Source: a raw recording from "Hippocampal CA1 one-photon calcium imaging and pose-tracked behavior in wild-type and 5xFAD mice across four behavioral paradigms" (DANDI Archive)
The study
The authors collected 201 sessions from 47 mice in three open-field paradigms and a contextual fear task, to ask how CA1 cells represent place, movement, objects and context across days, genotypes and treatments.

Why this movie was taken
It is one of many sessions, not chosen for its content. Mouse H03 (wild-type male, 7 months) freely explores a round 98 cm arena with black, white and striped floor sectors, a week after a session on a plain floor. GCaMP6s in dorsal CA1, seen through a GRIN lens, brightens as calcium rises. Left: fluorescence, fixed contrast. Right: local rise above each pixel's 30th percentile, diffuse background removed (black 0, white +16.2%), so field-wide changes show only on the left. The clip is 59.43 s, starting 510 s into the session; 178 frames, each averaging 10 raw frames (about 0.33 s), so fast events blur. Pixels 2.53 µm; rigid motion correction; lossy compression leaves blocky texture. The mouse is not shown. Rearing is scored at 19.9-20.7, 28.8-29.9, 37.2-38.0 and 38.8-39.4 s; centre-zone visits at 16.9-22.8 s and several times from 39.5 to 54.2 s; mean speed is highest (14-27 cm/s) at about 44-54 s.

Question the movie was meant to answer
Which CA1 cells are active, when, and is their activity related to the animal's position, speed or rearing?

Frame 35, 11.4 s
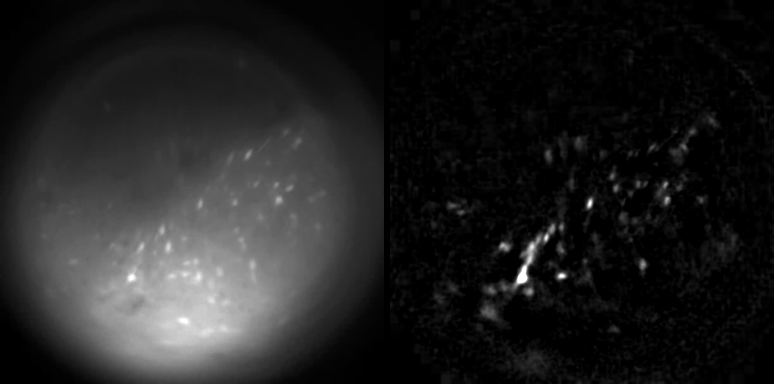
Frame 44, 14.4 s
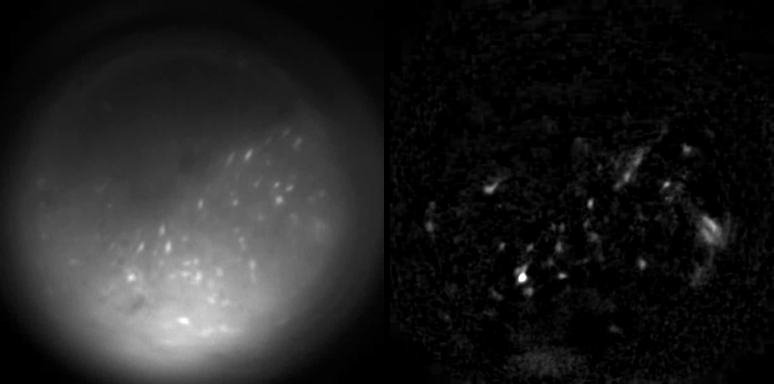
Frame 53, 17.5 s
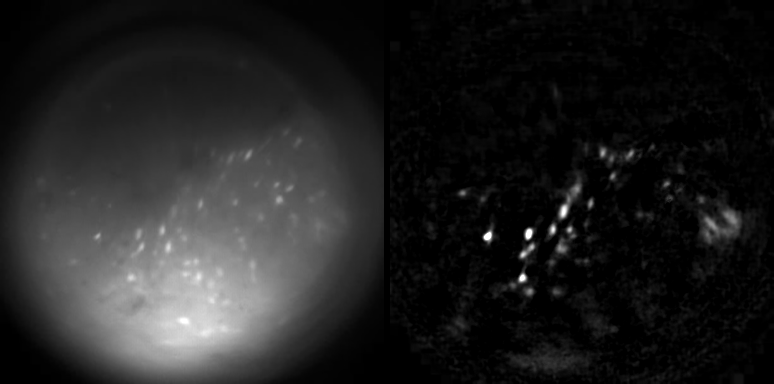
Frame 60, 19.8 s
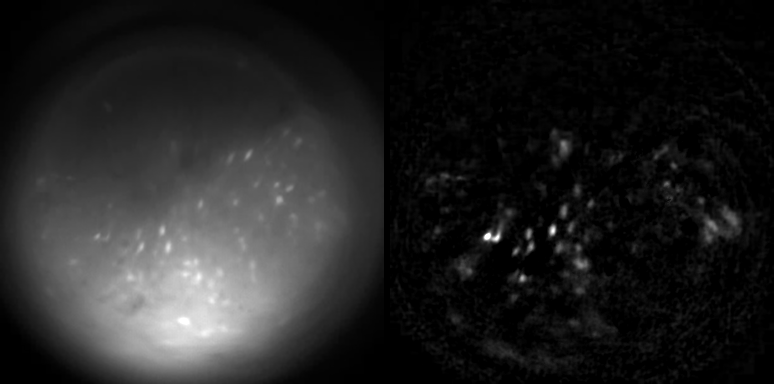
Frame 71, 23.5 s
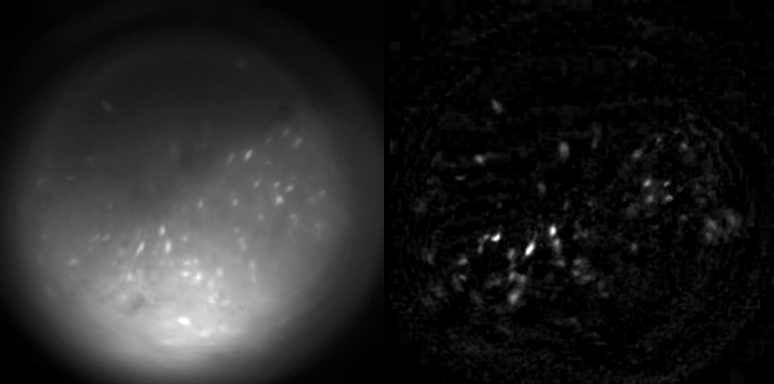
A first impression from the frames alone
Apparently the same cell bursts once with its dendrite lit and once with the soma alone. At 11.4-11.8 s the soma is teardrop-shaped with a long bright streak. At 30.2-30.6 s a very bright round soma at the same site, within a few micrometres, shows no streak. In other work, dendritic invasion by back-propagating spikes and dendritic plateaus is variable and depends on input and inhibition. A switch between soma-only and soma-plus-dendrite events in one cell would be informative for plasticity, but a rounder overlapping neighbour is a real alternative.

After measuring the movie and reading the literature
One cell, large and small events, dendrite dimmer
The same hippocampal neuron fires three times and the process leading from it brightens all three times; in the middle, much smaller event it is faint enough to look absent on the display, and whether it is also weaker than the event's size predicts is undecided.

Three tests are missing. There is one small event, so event-to-event variation cannot be estimated; the 30 Hz data are not available; and the soma is clipped in the source panel during both large events.

The first reader saw one CA1 cell fire with its dendrite lit at about 11 s, then with only the soma lit at about 29 s. The soma is at one site: after removing what was already glowing, the footprints coincide to a quarter of a pixel (0.6 µm) with correlation 0.96, and local drift is at most 0.2 px. The offset in raw centroids vanishes on subtraction. The second event begins at 28.9 s, not 28.5 s, and a third at 55.4-55.7 s again shows the streak.

The process brightens in 3 of 3 events. In the small one it rises 3.5 grey levels at 30-50 µm, against 12.4 and 10.7 in the large ones. A control run at the review stage supports this: in the small event none of 22 other directions around the soma, and none of 90 comparison windows before, after or in a quiet period, reaches the value on the dendrite's axis. The same soma, glowing as brightly late in the first event, gives no comparable line, so halo is not the cause. This contradicts soma-only firing in the proximal process; beyond about 61 µm an active neighbour prevents measurement.

Whether the process is weaker than event size predicts is undecided. For plain scaling: ratios of 0.116, 0.157 and 0.138 with overlapping ranges, a separately coded scan, and the onset frame of the third event, which is as low. Against it: a curved axis gives 0.063 against 0.151 and 0.130; the unclipped onset frame of the first event is nearly twice as high; and on the right panel the process is about half of what scaling predicts. That panel also clips and damps dim pixels, and saturates the soma in both events, which helps make the small event look bare. Streaks in the large events may include other cells' processes: a distal spot brightens about two seconds earlier in both.

A probably matching cell in the same mouse a week earlier gave a larger event with a streak and a smaller one with a weaker process. The other two movies gave no clean test.

The nearest opened paper, PMC6974354 (layer 5 cortex), already reports that smaller somatic events more often fail to be detected in dendrites. The record, as far as returned, has no dendritic analysis.

Verdict: one cell, no all-or-none switch nearby; a graded loss is possible, and would be of a known kind. Cause and mechanism are untested.

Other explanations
1. Graded weaker dendritic signal in the small event (back-propagation falling with spike rate, or indicator nonlinearity): about 0.5; a form of the same picture, not a switch. For and against as above. Needed and not possible here: more small events, unclipped soma, 30 Hz data.
2. Two overlapping cells (the first reader's alternative): about 0.05. Against: subtracted footprints coincide within 0.25 px (0.6 µm), r = 0.964. Cells stacked along the optical axis cannot be excluded in one-photon data. A neighbour at (131.4,269) that fires alone at about 2 and 51 s lies beside the proximal process and may contribute in E3.
3. Streak in E1/E3 inflated by other cells' parallel processes: about 0.3 as a contributor. For: the distal spot (156,237) rises at about 8.7 s and 54 s, before the soma; many neighbours are active in E3. This would lower the true large-event ratio.
4. All-or-none dendritic failure in the proximal process: under 0.03. A failure farther than 61 µm is untested.
5. Motion or focus: under 0.03; drift at most 0.2 px; focus was not measured separately.
6. Processing: display saturation, clipping below the 30th percentile and damping of dim pixels lower the visibility of faint processes on the right panel and probably help to make E2 look bare. Ten-frame averaging (0.33 s) merges spikes and hides onset order but would not by itself remove a process from one event. The source's lossy compression may weaken faint lines; not tested.

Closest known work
Nearest: PMC6974354 (opened, passages): V1 layer 5, two-photon GCaMP6s of soma, trunk and tuft. Same: smaller proximal events are more likely to fall below detection distally; at least 40 % of somatic events attenuate; one video shows a soma event not detected in the trunk. Differs: cortex, compartments resolved separately.
PMC13475495 (opened, passages): CA3 pyramidal cells, soma and apical dendrites in virtual navigation. Same: per-event dendrite/soma ratios; amplitudes generally well correlated within about 100 µm but not simple scaling. Its introduction says perisomatic CA1 dendrite activity dominantly coincides with the soma. Differs: CA3, head-fixed.
PMC12483510 (opened, passages): CA1 somatic transients of different sizes; states that somatic imaging cannot show dendritic plateaus. No dendrites measured.
PMC4289090, tried from memory, is not in the open collection and was not used.
Left as new: nothing established; only one small event in CA1 of a freely moving mouse.

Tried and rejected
Centroids without pre-event subtraction suggested two cells (0.9 px offset); gone after subtraction. A hand-chosen axis with large-scale background subtraction gave an E2 ratio near 0 at about 40 µm; with local flanks a process appears. Regression with the neighbour as covariate gave E2 0.08 ± 0.03 vs E1 0.12-0.15 and E3 0.15-0.22 at the two proximal segments, which is against pure scaling in E3. The population ratio-versus-amplitude control had only 1, 4 and 3 usable pairs in three movies; in the other movies small events tended to have lower ratios (medians 0.070 vs 0.105 and 0.042 vs 0.192), but unverified. In the direction control, one neighbour direction in frame 166 exceeded the process (6.8 vs 5.6), so that frame is a weaker comparison.

